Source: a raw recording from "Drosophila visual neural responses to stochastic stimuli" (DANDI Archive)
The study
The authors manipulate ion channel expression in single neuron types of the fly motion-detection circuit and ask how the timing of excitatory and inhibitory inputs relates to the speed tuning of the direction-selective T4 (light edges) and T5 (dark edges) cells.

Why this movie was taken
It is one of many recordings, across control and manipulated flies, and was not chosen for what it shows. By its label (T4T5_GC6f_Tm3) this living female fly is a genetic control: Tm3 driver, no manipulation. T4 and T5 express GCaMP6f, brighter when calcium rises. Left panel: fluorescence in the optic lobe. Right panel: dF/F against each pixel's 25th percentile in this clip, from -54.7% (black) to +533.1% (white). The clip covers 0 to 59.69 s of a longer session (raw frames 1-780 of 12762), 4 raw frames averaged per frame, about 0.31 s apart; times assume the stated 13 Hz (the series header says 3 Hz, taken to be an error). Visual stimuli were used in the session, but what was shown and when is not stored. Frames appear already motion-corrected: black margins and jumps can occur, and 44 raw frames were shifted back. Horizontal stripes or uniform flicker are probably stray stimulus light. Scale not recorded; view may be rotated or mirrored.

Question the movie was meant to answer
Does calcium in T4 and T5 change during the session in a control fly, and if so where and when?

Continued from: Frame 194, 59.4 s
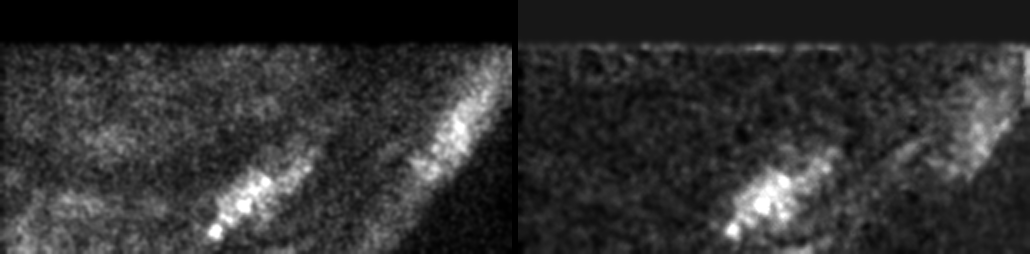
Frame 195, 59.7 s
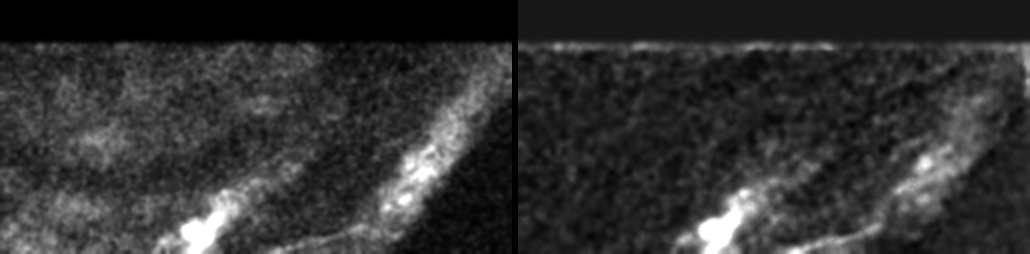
The sixth T4/T5 response is still strong and moving as the clip ends. Calcium has advanced another step away from the oblique band: the lobes that peaked at 59.4 s drop to a dim tail, while processes at the edge of the imaged area merge into a saturated patch. The resting patches stay in place, so this repeats the route of the first two bouts and again fits an edge recruiting retinotopic neighbours.

The brightest segment of the band also shifts along it in the same direction, becoming beaded, while its earlier part dims. The fine process joining the band's end brightens strongly in dF/F and runs toward the strip, closely repeating the pattern at 11.7 s. Because this pattern comes at the same stage of both sweeps, the simplest reading is one population of T4 cells seen at three levels: dendrites in the band, axons in the fine process, terminals in the strip. The reverse order in the third bout supports this, since a change of depth would not be expected to run both ways along the band in step with the terminals. A small contribution from tissue displacement remains possible.

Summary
T4 and T5 compare inputs from neighbouring points in visual space and, from other work, raise calcium when an edge moves their preferred way. Here GCaMP6f showed long rest broken by six local responses. The first travelled along a strip on the band-facing side of the neuropil, away from the oblique band, from 10.5 s, and faded by about 15 s. A second, weaker one took the same strip and direction from 22.8 to 24.6 s, with a faint tail at the margin to about 28 s. A third ran the opposite way, toward the band, in the neighbouring deeper strip from 32.9 to 35.4 s. A fourth lit the far margin from 36.0 s and faded by about 39 to 40 s. A fifth swept along the deeper strip toward the band from 45.2 to 47.4 s. A sixth repeated the first from 58.8 s and was unfinished at 59.7 s. In the first, third and sixth, a calcium wave also ran along the band, in step with the strip. Stray screen light rose during bouts one, three, four and six and fell during two and five, so light and dark edges probably alternated.

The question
Yes. Calcium in T4/T5 clearly changes in this control fly, in brief, local, travelling bouts against a quiet background. Frames at 0.0 and 24.9 s show rest; 11.7, 36.6 and 59.7 s show strong responses. Resting patches keep their places and pattern while the signal travels, so neither slip nor refocusing explains it. Two other control flies respond at similar times, with reversed travel in the third bout in at least one, so the bouts follow the stimulus protocol. By edge polarity, T4 probably carries bouts one, three, four and six and T5 bouts two and five. The stimulus record itself is missing, the cells are not separately labelled, and one clip cannot describe the whole session.

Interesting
1. Calcium runs along the band and strip together, and reverses in both during the third bout, with fine processes between them lighting up at matching stages. This looks like T4 dendrites in medulla layer 10, their axons and their terminals. The band is silent in both falling-light bouts, as expected because T5 dendrites lie in the lobula [PMC6338461]. Confidence is fairly high; T4-only and T5-only drivers would test it.

2. Opposite directions use adjacent strips, not one shared path: away from the band in bouts one, two and six, toward it in three and five. Neighbouring lobula plate layers with opposite preferred directions would do this, possibly layers 1 and 2 [PMC5582866], though the layers are not labelled. Logged edges in four directions would settle it.

3. The image jumps by a large amount only at 11.4, 23.4 to 23.7 and 34.5 s, always within a bout and after calcium had risen. The fly may react to the stimulus, or the bright moving signal may mislead the alignment. Confidence is low. Tracking behaviour and aligning on a calcium-independent marker would distinguish these.

